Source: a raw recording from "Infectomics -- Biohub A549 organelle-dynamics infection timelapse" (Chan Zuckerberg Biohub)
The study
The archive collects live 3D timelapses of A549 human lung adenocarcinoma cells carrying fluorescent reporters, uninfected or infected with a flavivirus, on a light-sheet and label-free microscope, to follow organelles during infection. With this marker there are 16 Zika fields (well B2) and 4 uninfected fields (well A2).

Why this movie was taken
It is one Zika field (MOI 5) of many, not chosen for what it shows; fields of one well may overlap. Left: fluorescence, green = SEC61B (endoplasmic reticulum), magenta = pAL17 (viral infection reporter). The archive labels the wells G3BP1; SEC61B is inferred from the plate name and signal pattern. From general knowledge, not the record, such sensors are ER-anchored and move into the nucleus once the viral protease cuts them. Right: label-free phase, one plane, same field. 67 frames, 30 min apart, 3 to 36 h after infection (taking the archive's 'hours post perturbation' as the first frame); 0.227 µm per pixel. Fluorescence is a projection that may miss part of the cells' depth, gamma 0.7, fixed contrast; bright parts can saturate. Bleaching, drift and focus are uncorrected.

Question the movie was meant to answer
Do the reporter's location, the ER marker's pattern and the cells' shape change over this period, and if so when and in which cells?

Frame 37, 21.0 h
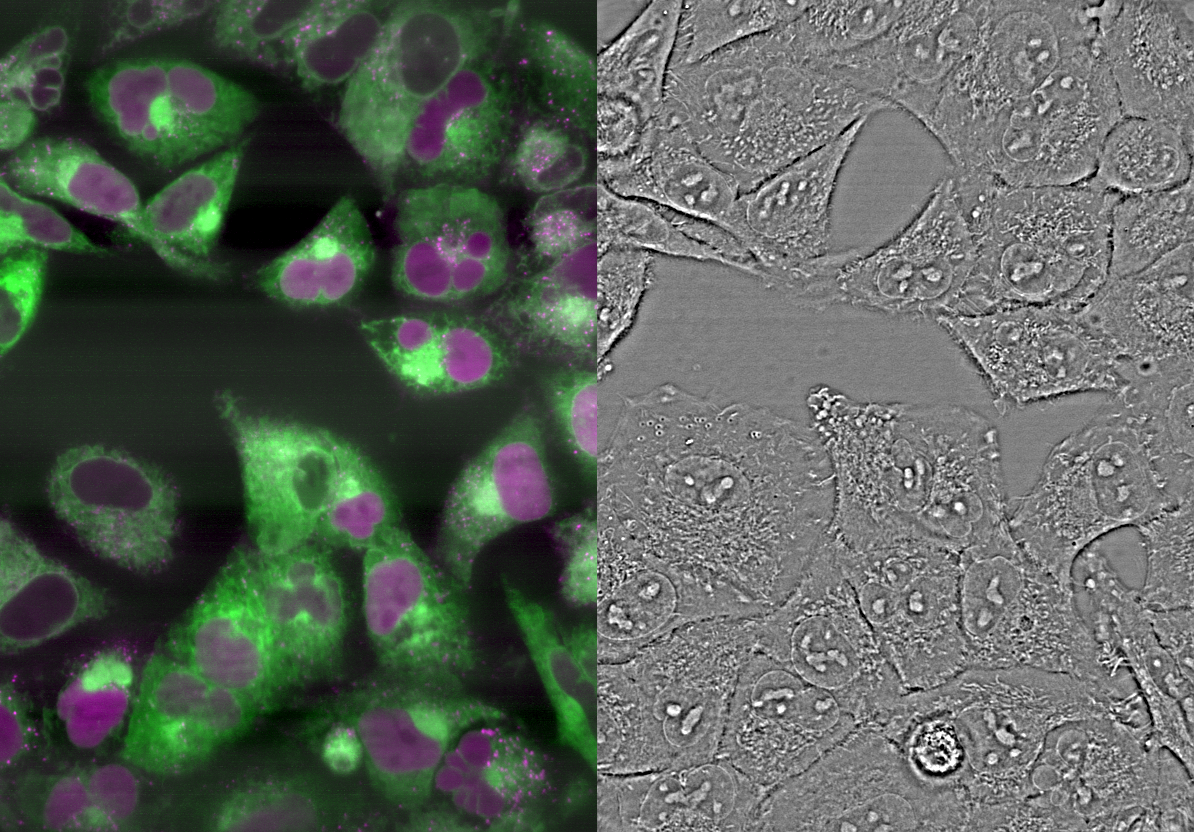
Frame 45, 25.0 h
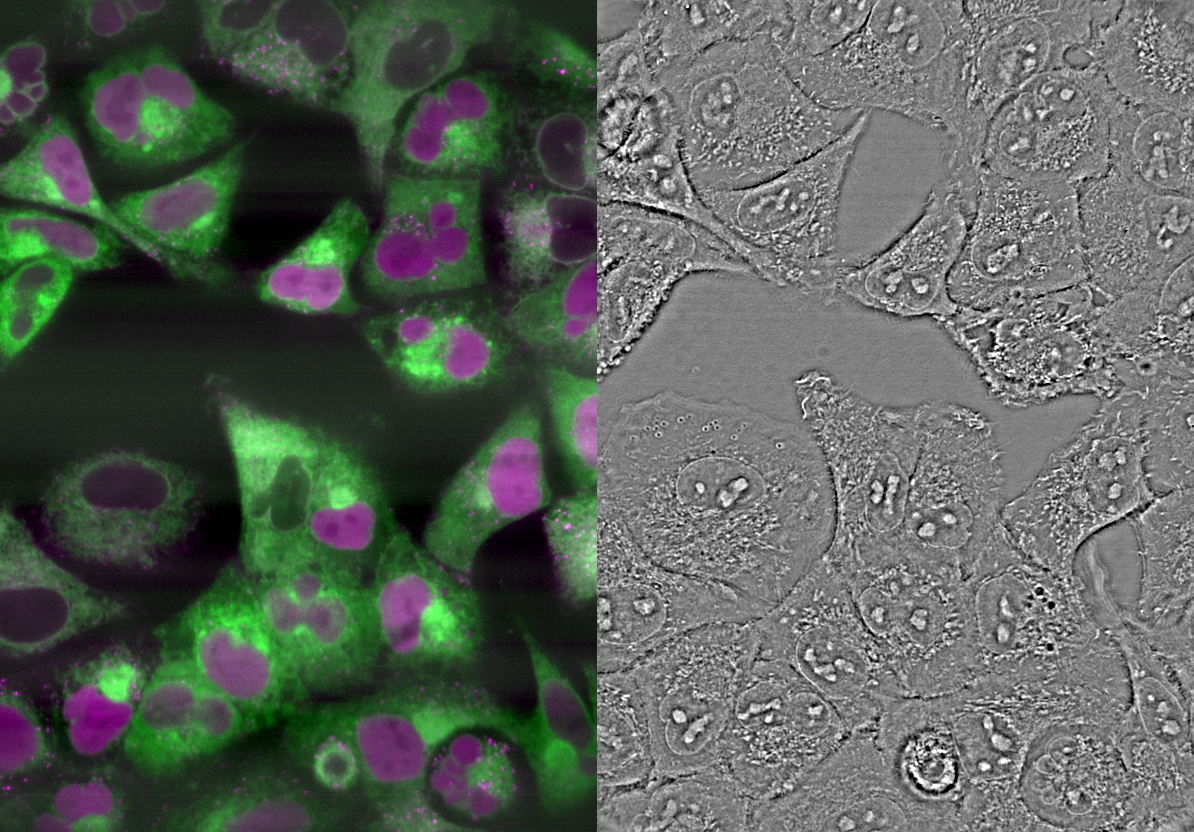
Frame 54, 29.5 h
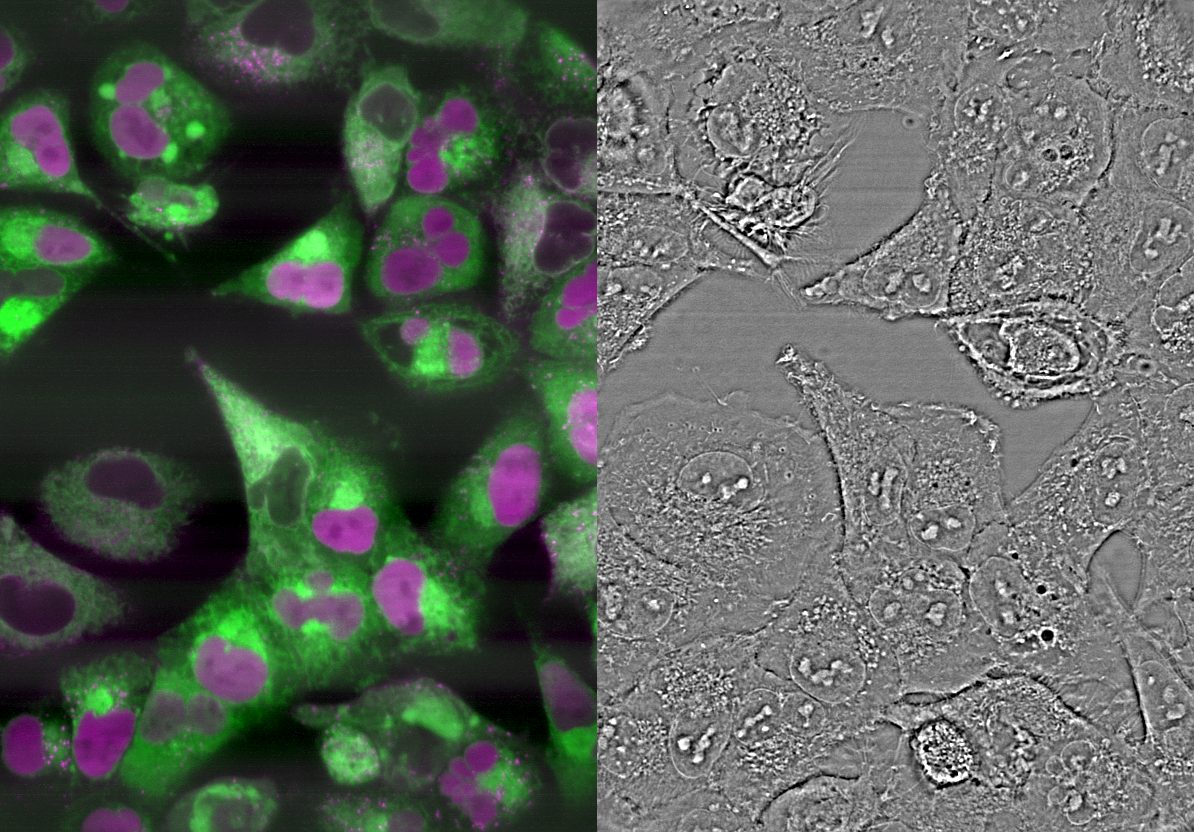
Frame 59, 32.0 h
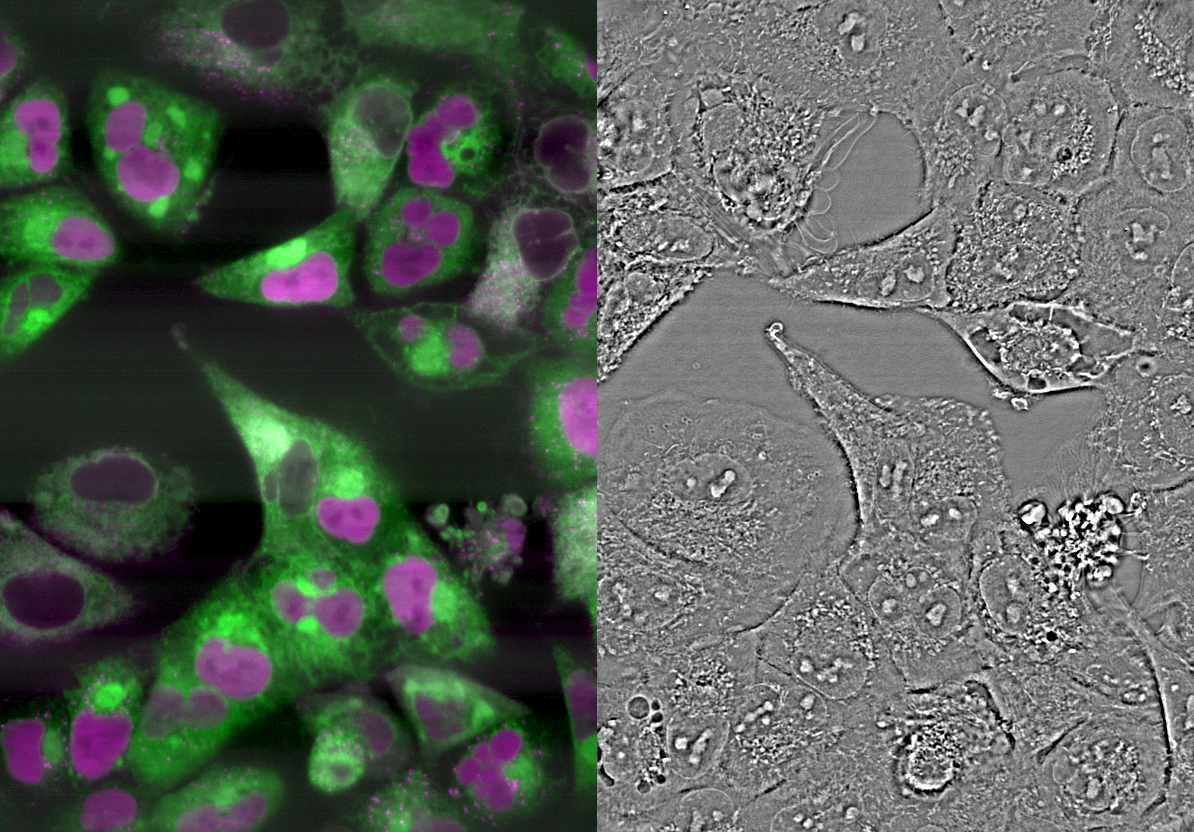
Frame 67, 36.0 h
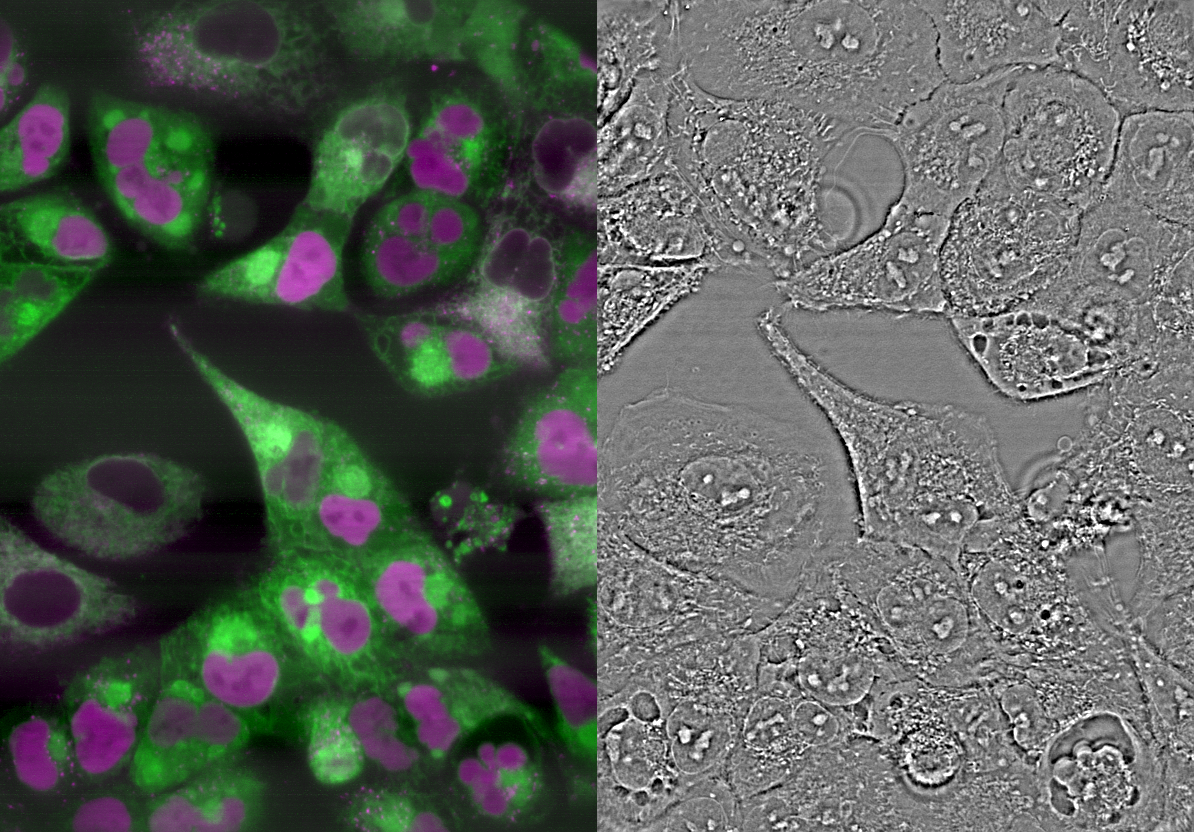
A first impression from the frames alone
Large clear spaces swell, collapse and swell again, so vacuolation may be cyclic. Wide clear spaces surround the central ER mass at 28-30 h and narrow at 31 h. By 32 h the cell is flatter and angular with much less empty space. They are wide again at 33 h, septate at 34 h, large rounded vacuoles at 35 h, and mostly gone at 36 h. The 36 h recovery is thus the second collapse, which makes reversibility more credible than a single last frame does. Cycles of fluid influx and release (vacuole fusion with the surface, or osmotic regulation) could explain it. Nuclear pAL17 is retained, so the cell is not simply lysing.

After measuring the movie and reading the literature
Infected cell's fluid spaces shrink and reappear
In one Zika-infected lung cell, large clear spaces around the nucleus open, nearly vanish, reopen within about an hour and shrink again, but the nucleus also slips out of the imaged layer as they reopen, so true emptying and refilling is not proven.

The test that would decide this, space volume and cell height in 3D, could not be run. What follows concerns one cell, with one full close-and-reopen and a second close seen only in the last frame.

The cell below the triangular cell carries two nuclear lobes filled with reporter and a bright central ER mass. From about 24.5 h clear pockets open at its left end; by 28.5-29 h they nearly surround the nuclei and ER mass. They sit inside the outer SEC61B rim and are later divided by thin SEC61B-positive septa, so they are intracellular and probably ER-bordered.

SEC61B-free area falls from 0.28 of the cell at 28.5 h to 0.11 at 31 h, rises to 0.42 at 32.5 h, stays at 0.26-0.31 from 33 to 35.5 h, and falls to 0.18 at 36 h. Phase agrees by eye: few spaces at 31.5 h, many at 32 h, few at 36 h. The 32 h frame is therefore reopening, not collapse as first read.

The projection could have produced part of this, because it does not span the cell. When the spaces look largest (32.5-33.5 h), nuclear reporter in the slab falls from 591 to 89-154, and it returns to 625 at 36 h, while the neighbour stays at 823-1211 and other nuclei keep their area. This cell alone changes height, tilt or nuclear position, close to the stated refuter. Other measurements go against a purely axial reading: 29.0 and 31.0 h have similar nuclear capture (554 and 471) but twofold different space (0.24 and 0.11); 30.5 h has low capture with little space; and the outline barely changes when the cell looks flatter.

No clear cycle was found in 4 other Zika movies, one of them seen in only four frames. Of about 5 vacuolated cells or clusters followed, about 4 mainly grow or persist, and one in 002001 is a weak candidate in phase. The uninfected movie shows none in ten frames.

No paper comes with the record. Zika-induced ER-derived vacuolation linked to paraptosis-like death is known (review PMC6971992, opened, a check, citing Monel 2017, not read). Shrinking and reopening in Zika was not found in the searches made. Retained nuclear reporter argues against lysis up to 36 h but supports no pump-and-release mechanism, which is untested. "Cyclic" is too strong for one and a half cycles in one cell; "reversible in appearance" is justified.

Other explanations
1. True influx and release of fluid as the main cause, about 25%. For: both image modes, unchanged outline with apparent flattening, change at similar nuclear capture. Against: no 3D volume, one complete cycle in one cell, no surface fusion seen, a cell-specific axial change coincides with the largest apparent refilling; most other vacuolated cells followed do not do it.
2. Fusion and fission of spaces at constant total volume as the main cause, about 10%. For: septa and rounded compartments at 34-35 h. Against: nothing decisive without 3D.
3. Other causes together, about 5%. Field-wide focus or stage jump at 31-36 h: the neighbour's nucleus and the median of other nuclei do not fall, and shifts are at most about 2 px. A real shift of about 11 px at frame 51 and a brightness step at frame 52 may affect the rise at 28.5 h. Gaps outside the cell: the spaces lie inside the SEC61B rim and are crossed by SEC61B septa. Bleaching or saturation: changes reverse, and under 1% of target-box pixels saturate in the frames checked.

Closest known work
Nearest opened: PMC6971992 (opened; review). Citing Monel et al. 2017 (EMBO J; not found in two targeted searches, not read), it says time-lapse and electron microscopy showed extensive ER-derived vacuoles in Zika-infected cells ending in paraptosis-like death. Same: Zika, large ER-linked vacuoles. Differs: presented as leading to death; the passages read do not describe shrinking and reopening. Left as new: only the apparent shrink-and-reopen in one cell.
PMC6385239 (opened): gambogic acid gives ER- and mitochondria-derived vacuoles seen with GFP-Sec61beta. Differs: drug, no cycles in the passages read.
PMC10754076 (opened): Zika concentrates ER into perinuclear masses in live imaging; likely matches the bright central mass. No vacuole passage returned.
PMC9640912 (opened): live dengue protease reporter with ER marker; perinuclear ER signal rises. No vacuole passage returned.
PMC9555206 (not opened, hit): heparin inhibits Zika-induced vacuoles in neural progenitors.
PMC9944300 and PMC6023832 (not opened, hits): giant-vacuole dynamics in other cell types; leads only.

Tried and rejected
Not possible here: 3D vacuole volume and cell height; faster imaging; lumen or fluid-phase dyes. Automated phase segmentation of vacuoles missed spaces plainly visible by eye, so its numbers are discarded and phase agreement is by eye only. Nuclear masks in checks merge nuclei with the ER mass in early frames and are not used there. The neighbour's integrated pAL17 before frame 58 is affected by its colour gate and box (469-751, against 823-1211 later; its rho with space fraction is +0.56), so only frames 58-67 are compared. Field-wide focus jump was tested and rejected for 31-36 h. Other cells were followed by eye only: 002000, 002001 phase, 002002. Some large dark areas in checks are nuclei lacking reporter and were not counted. Field 001001 was seen in four frames, the control in ten.

